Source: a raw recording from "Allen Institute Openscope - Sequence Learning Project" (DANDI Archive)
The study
Head-fixed mice on a running wheel passively watch three 2 s natural movie clips (A, B, C: greyscale close-ups of mice and their surroundings) while multi-plane two-photon imaging covers four visual cortical areas at two depths each. Random-order sessions come before and after training sessions, in which A-B-C repeats for 50 min, followed by 20 min of random order.

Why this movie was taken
It is one recording of many, collected to study prediction in cortex, and was not chosen for what it shows. Awake male mouse 683238 (100 days, Cux2-CreERT2;Camk2a-tTA;Ai93) has no earlier training session on record; this is 20 min into the session, repeats 196-206 of 500. The plane is posteromedial visual cortex (PM), 271 µm deep. GCaMP6f in upper-layer excitatory neurons brightens when a cell fires. Left: fluorescence, fixed contrast. Right: same field as dF/F against each pixel's median in this clip, 0% (black) to +74% (white); decreases are not shown. Flickering speckle is noise. 142 frames, about 0.42 s apart (four raw frames averaged), 0-59.32 s; pixels 1.2 µm. Clips run back to back: C on at -1.2 s, A 0.8, B 2.8, C 4.8, then every 2 s in the same order. Running speed 0 throughout. Motion-corrected by the authors; cropped, shrunk and smoothed.

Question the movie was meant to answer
Do cortical neurons come to predict a learned sequence, and is this common to several areas? Here: which spots brighten, when, and is there any relation to the clips?

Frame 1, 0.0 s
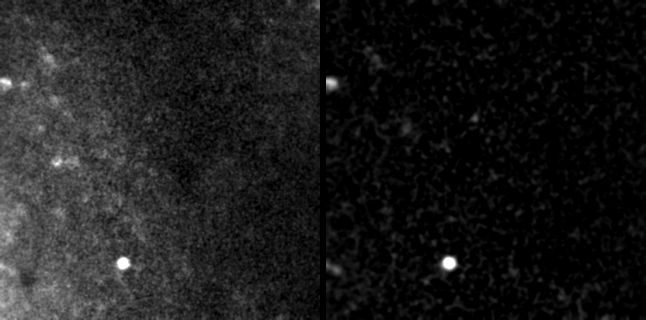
These are excitatory neurons of upper cortex, probably deep layer 2/3 at this depth, in PM, a higher visual area that receives input from primary visual cortex and elsewhere. When such a cell fires, calcium enters through voltage-gated channels and binds GCaMP6f. The fluorescence outlasts the spikes by hundreds of milliseconds, so each frame reports recent firing. In other work, neurons in these layers fire sparsely and receive feedback as well as feedforward input, a possible route for prediction. With A-B-C now repeated about 200 times, a learned sequence might appear as firing locked to one clip or shifting ahead of it; visual tuning alone would also give locking.

At this moment, 1.2 s into clip C in a stationary mouse, the population is mostly quiet. One compact, roughly soma-sized source in the lower left is strongly active, standing out in both raw signal and dF/F, and a second at the left border is also above its baseline. A fainter rise lies lower on that border. Another bright source between them is dark in dF/F, so it is not above its usual level. The dim right side may reflect weak expression or poor optical access, so silence there is uncertain. One frame cannot tie either active cell to C.

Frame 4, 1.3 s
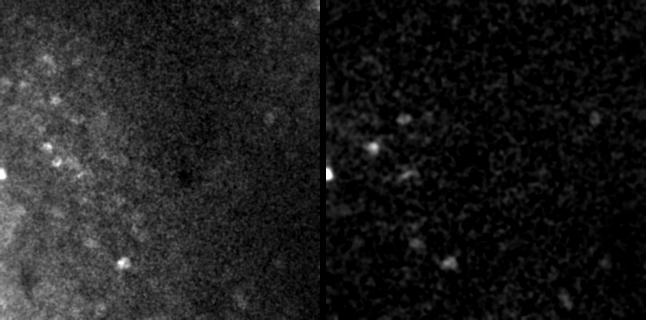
The active set turns over as C gives way to A (onset 0.8 s). The lower-left neuron probably ended its burst near the start: it is strongest at 0.0 s and dims steadily to a faint remnant, as expected when calcium is cleared and GCaMP6f unbinds. The upper left-border source is nearly gone by 0.4 s.

A different cell, farther down that border, rises weakly at 0.4 s, while C is still on, and is strong at 0.8 and 1.3 s. Its start therefore precedes A; late-C content, anticipation of A or spontaneous firing could each explain it. Two left-side neurons first stand out at 0.8 s; one then fades while the other persists. Frame averaging blurs whether they fired just before or just after the switch.

A lower-right cell brightens by 0.4 s and fades by 1.3 s, when a faint soma appears farther up the right side, so the dim region does contain detectable active neurons. Later repeats must show whether any of this timing recurs.

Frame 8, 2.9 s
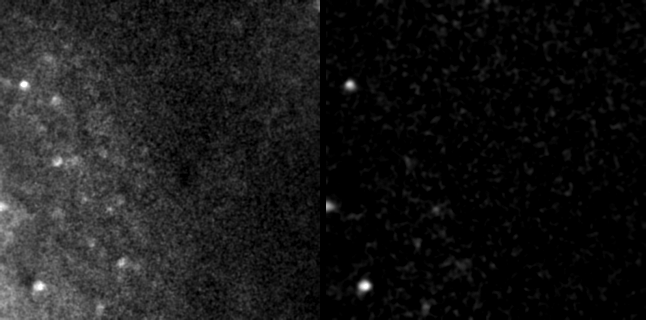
Activity passes through a succession of different neurons during A, with no field-wide response, so firing stays sparse. The left-border cell that started before A fades at 1.7 s and is nearly gone by 2.1 s. Meanwhile a lower-left neuron, faint at 1.3 s, peaks at 1.7 s, about 0.9 s into A, then declines over the next second or so. That fast rise and slower fall suggest one brief burst followed by calcium clearance. Another cell farther down the border is faint at 1.7 s, strong at 2.1 and 2.5 s, and fading at 2.9 s. Such staggered timing would fit neurons driven by different moments of the clip, but spontaneous firing remains possible.

Around B onset (2.8 s), two more neurons become prominent. One near the lower-left corner is already faintly up at 2.5 s, so its rise begins before B; the upper-left one appears only at 2.9 s, and averaging cannot place its spikes before or after the switch. Neither is yet evidence of prediction without recurrence.

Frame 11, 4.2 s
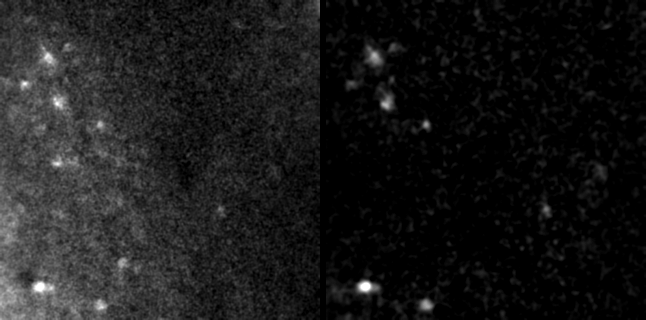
Midway through B, several more neurons become active at once, making this the busiest stretch so far, though most of the population stays quiet. The upper-left cell that appeared at B onset is already faint by 3.4 s, consistent with a brief burst. The lower-left neuron that began before B brightens further and stays bright to 4.2 s, so it is probably still firing. A neighbour along the bottom edge, barely detectable at 2.9 s, is clear from 3.4 s and weakening by 4.2 s.

Near the top left, an elongated source appears at 3.4 s, peaks at 3.8 s, about 1 s into B, and shrinks to a dimmer body by 4.2 s. It is probably a soma with a thick dendrite in the plane, filled with calcium by spiking. A second cell below it joins at 3.8 s and persists, while a lower-right cell flashes mainly at 3.8 s. Shared B content could align them, as could a spontaneous population event or, less likely, slight focal movement.

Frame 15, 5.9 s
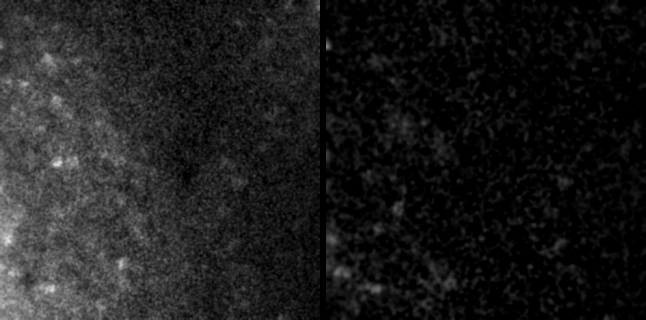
The neurons that were active together in B fall quiet around the switch to C (4.8 s), and early C brings a brief scatter of weak sources rather than strong bursts. The upper-left pair is already dimmer at 4.6 s and almost at baseline by 5.0 s, as expected if firing stopped late in B and calcium was cleared.

Beside the bright lower-left neuron, an adjacent source that was only a shoulder at 4.2 s matches it at 4.6 s and outlasts it slightly. Their different time courses suggest two neighbouring cells. Both are faint by 5.9 s. A left-border cell appears at 4.6 s and fades by 5.5 s; frame averaging leaves its onset before or after the switch uncertain. At 5.0 s more sources are detectable at once than at any earlier moment, most of them weak and in the lower left, where a diffuse haze suggests that neuropil contributes; one nearer the corner lasts somewhat longer than the rest.

The current frame is near the same point in C as 0.0 s, yet no neuron is comparably strong. That earlier burst was therefore not reliably driven by C, though trial-to-trial variability could hide weaker tuning.

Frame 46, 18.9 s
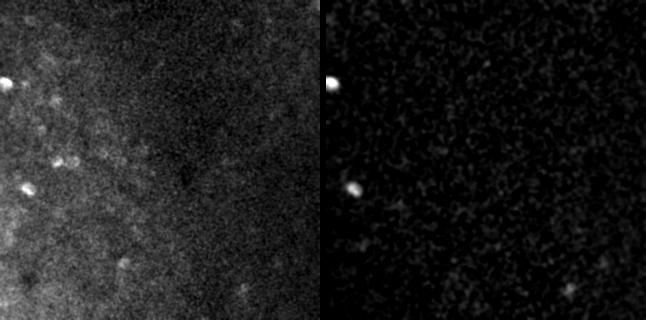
The plane is still firing sparsely, but a few neurons now burst harder than any at 5.9 s, and some begin to repeat. At 7.2 s, 0.4 s into A, a central neuron and an upper-left cell burst together. Both fire again early in B (9.3-9.7 s), with an upper-right cell, and the plane is then almost silent from 11.8 to 13.0 s. The central neuron bursts once more at 15.1 s, just into B; its rise is already present at 14.7 s, in a frame that spans the switch. It favours B so far but is not exclusive to it.

A left-side neuron and its adjacent neighbour first rise late in B (10.1-10.9 s). The left-side neuron fires again in A from 13.5 s, and by 14.3 s a border cell below it and another upper-right cell have joined. It brightens once more at 16.8 and 18.9 s, so its firing is not confined to one clip. The neighbour shares the 16.8 s rise but peaks alone at 18.1 s, so the two fire partly independently. A lower-right cell that is strong at 16.0 s fades slowly.

At C onset (16.8 s) the upper left-border neuron is intensely active, after a faint rise in the frame before C. A thin process beside it is probably a dendrite carrying spike-evoked calcium. The soma stays bright throughout C, so it probably fires repeatedly, and is weaker by 18.9 s. It was only faint at the previous C onset (10.9 s) and silent at 5.9 s, so any drive from C is variable.

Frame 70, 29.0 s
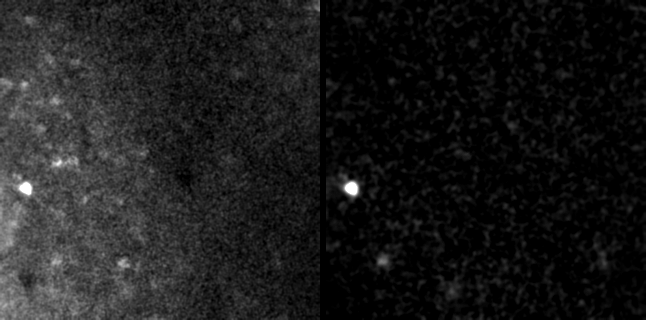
The plane keeps its sparse, changing firing, but several timings now recur. The border cell below the left-side neuron fires at 20.2 and 26.1 s, 1.4 and 1.3 s into A. With 14.3 s that makes three consecutive repeats late in A, as expected of a neuron driven by one passage of the clip. The upper-left cell fires at 21.5 and 27.3 s, 0.7 and 0.5 s into B, much as at 9.7 s. The upper-right cell of 14.7 s fires again at 26.5 s, at the end of A.

The central neuron also fires early in B on both repeats (21.5 and 26.9 s) and decays by 29.0 s. The second burst is already building from 26.1 s, so late-A content, anticipation or spontaneous firing could contribute. It is also active at 23.1 s in C, so it is not exclusive to B.

The left-side neuron fires strongly in A, wanes through C, then fires strongly again across A and B, and remains bright at 29.0 s. Its neighbour peaks late in C (24.0-24.4 s), much as at 18.1 s, but is equally strong late in B (22.3 s), so it is not C-specific. The border neuron so active in the previous C is only faint at 23.1 s, then almost gone.

At 24.0 s a second upper-right cell fills two branches with calcium; these fade before the thicker body, as expected where thin dendrites clear calcium faster. These repeats suggest clip-related timing but cannot separate visual tuning from prediction.

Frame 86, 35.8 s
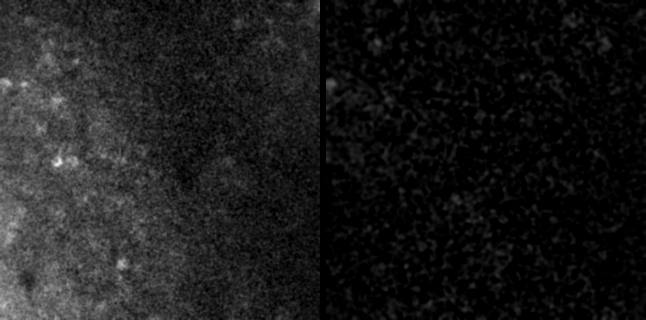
A small group of neurons fires together late in A, then the population falls almost silent through B and into C. At 32.4 s, 1.6 s into A, the border cell below the left-side neuron is strongly active, its fourth consecutive late-A response. The upper-right cell of 14.7 and 26.5 s peaks with it at 32.4-32.8 s, and a separate cell beside the central neuron is up at 32.0-32.4 s. Late-A content is the simplest cause of the recurring pair; a purely spontaneous event would not be expected to return at this point.

The central neuron is only faintly up at 31.1 s and at B onset (32.8 s), after strong firing early in the four preceding B clips, and is at baseline by 33.7 s. Its response therefore varies greatly from repeat to repeat. The upper-left cell fires 0.4 s into B (33.2 s), for the third B in a row, and fades by 34.1 s.

The left-side neuron stays bright across C into A, weakens from 32.4 s and is gone by 33.7 s, indicating prolonged firing not tied to one clip. Its neighbour is only faintly up late in C (30.3 s), weak support for its earlier timing. A bottom-edge cell also fires late in C (30.3-30.7 s), as it did at 6.3-6.7 s.

By 34.5-35.8 s almost nothing exceeds baseline, except the upper left-border neuron, faintly up from 34.9 s, just after C onset.

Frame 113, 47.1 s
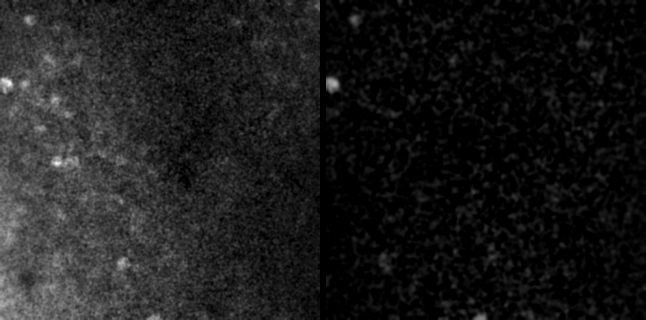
The clearest recurrence so far belongs to the border cell below the left-side neuron, which fires at 38.3 and 44.6 s. It has now fired late in A on six consecutive repeats, each time peaking 1.3-1.8 s after onset, the last at about half its previous strength. In mouse V1, responses to repeated movies likewise come as brief, precisely timed episodes of variable strength (PMC8397750), so visual tuning would suffice. A cell just below the central neuron is also up in both A clips (37.9 and 44.2 s), though it fires at 40.8 s too.

The upper left-border neuron is active around C on two repeats, but starts differently. It is well up by 40.0 s, 0.8 s before C, stays up to its 41.2 s peak and is at baseline by 42.1 s. On the next repeat it rises at 46.7 s, in a frame that spans C onset, and is strong at 47.1 s. Early-C tuning alone does not explain the first start; late-B drive, spontaneous firing or anticipation could.

The upper-left cell fires weakly at 39.5 s and strongly at 45.4 s, 0.6-0.7 s into B. It also fired at 37.0 s, just into A, so its preference for B is not absolute. At 45.4 s the branched upper-right cell joins it, as does the central neuron, already faint at 45.0 s. The branched cell had also lit in C (24.0 s), so it is not B-specific. By 46.3 s they have mostly faded. The left-side neuron stays silent throughout.

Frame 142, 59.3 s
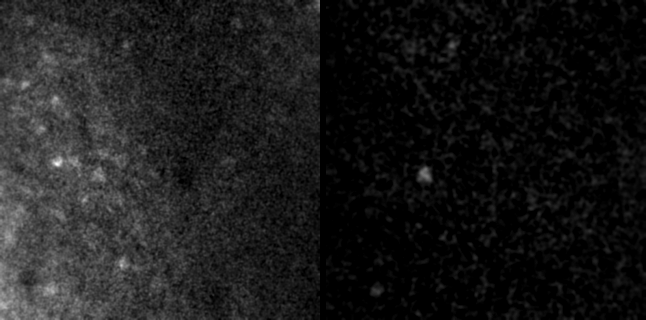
The border cell below the left-side neuron fires late in A for a seventh consecutive repeat (50.1 s), with the cell just below the central neuron at its strongest, but is silent through the last A (54.8-56.8 s). The central neuron follows at 50.9 s, just into B. The upper-left cell barely responds in that B, then is strong at 57.2 s, 0.4 s into the next. Repeated timing with occasional failures fits visual tuning whose strength varies, perhaps with brain state or adaptation.

The upper left-border neuron fires in C for a third consecutive repeat, strong from 53.0 s (0.2 s after onset), then fading to baseline by 54.7 s. It is not up beforehand this time, and is silent at 59.3 s, 0.5 s into the next C. A bottom-edge cell fires late in C on both repeats (48.4 and 54.7 s), outlasting the border neuron.

A separate cell to the left of the central neuron and slightly below it is weakly active at 57.2 s, in B, and at 59.3 s, in C. In A, a left-side source lights at 55.5 s with a thin process, probably a dendrite, and a lower-left cell follows at 56.4 s. Another lower-left neuron bursts mid-B (58.1 s) and decays by 59.3 s.

Overall, firing is sparse but several neurons are tied to particular moments of the clips. This minute of fixed order cannot show whether any of that timing is learned prediction.

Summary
Upper-layer excitatory neurons in PM fire sparsely, and each burst lets in calcium that GCaMP6f reports for about a second or longer. On average about three of some 70 sources that light up are active at once, and the set keeps changing. Several neurons nevertheless return to the same moment of the clips. A border cell below the left-side neuron peaks 1.3-1.8 s into A on seven consecutive repeats (14.3 to 50.1 s), but not on the first two or the last. An upper-left cell fires early in eight of ten B clips, twice weakly, and sometimes early in A. A bottom-edge cell fires late in about five of nine C clips. The central neuron is active around the start of most B clips, and the upper left-border neuron around the start of several C clips, both with very variable strength. The left-side neuron instead fires in repeated bursts from about 10 to 33.5 s, across all clips, then stays nearly silent. Activity almost stops at 11.8-13.0 and 34.5-35.8 s. No field-wide event was seen.

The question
Yes for a relation to the clips; no for learned prediction. The population pattern resembles itself at multiples of 6 s, the sequence length, more than in any of 2,000 versions with each cycle's timing shuffled. The same resemblance appears in this field during training the next day, and not in random order the day before. In that random-order recording, made before any training on record, the cell just below the central neuron fires 1.0-1.4 s into A in three of eight presentations and in no other clip. The upper-left cell fires early in B after A, grey or C, and sometimes early in A or C. Fixed order is therefore not needed for such timing. The central neuron often rises before B, which could look like anticipation, but in random order it fired as A ended three times, with C or grey next. Late-A drive is thus enough. The upper left-border neuron was well up 0.8 s before C at 40.0 s and faintly up just before C at 16.4 s, but not before the C at 52.8 s. Late-B drive, spontaneous firing or anticipation remain possible. Longer random-order recordings, omitted clips and the other areas are needed.

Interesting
First, the late-A border cell could be a case of change with experience. It fired late in A on seven of ten repeats here, but in only one of seven usable presentations in random order a day earlier; the next day it was late-A again on some repeats, mostly weaker. Confidence in its timing here is high, in learning low, because the earlier plane was 8 µm deeper, presentations were few and brain state may have differed. Compare all A presentations across days after matching depth.

Second, the left-side neuron's bout lasts nearly four sequence cycles, crosses all clips, then stops. Its adjacent neighbour is active over much of the same period, though its individual peaks often differ. Slow changes in local input, excitability or arousal could cause this. The bout is certain, its cause unknown. Compare it with pupil size and face movement, and look for similar bouts during grey screen.

Third, one left-side source is bright in raw fluorescence throughout, with dF/F never above about 5%, and it is just as bright and nearly as steady in the recordings a day before and a day after. It could be a strongly expressing quiet cell, a steadily firing one, or an unhealthy cell with indicator in its nucleus. Confidence in its steadiness is high, in its cause low. A high-resolution stack and targeted electrical recording would distinguish these.

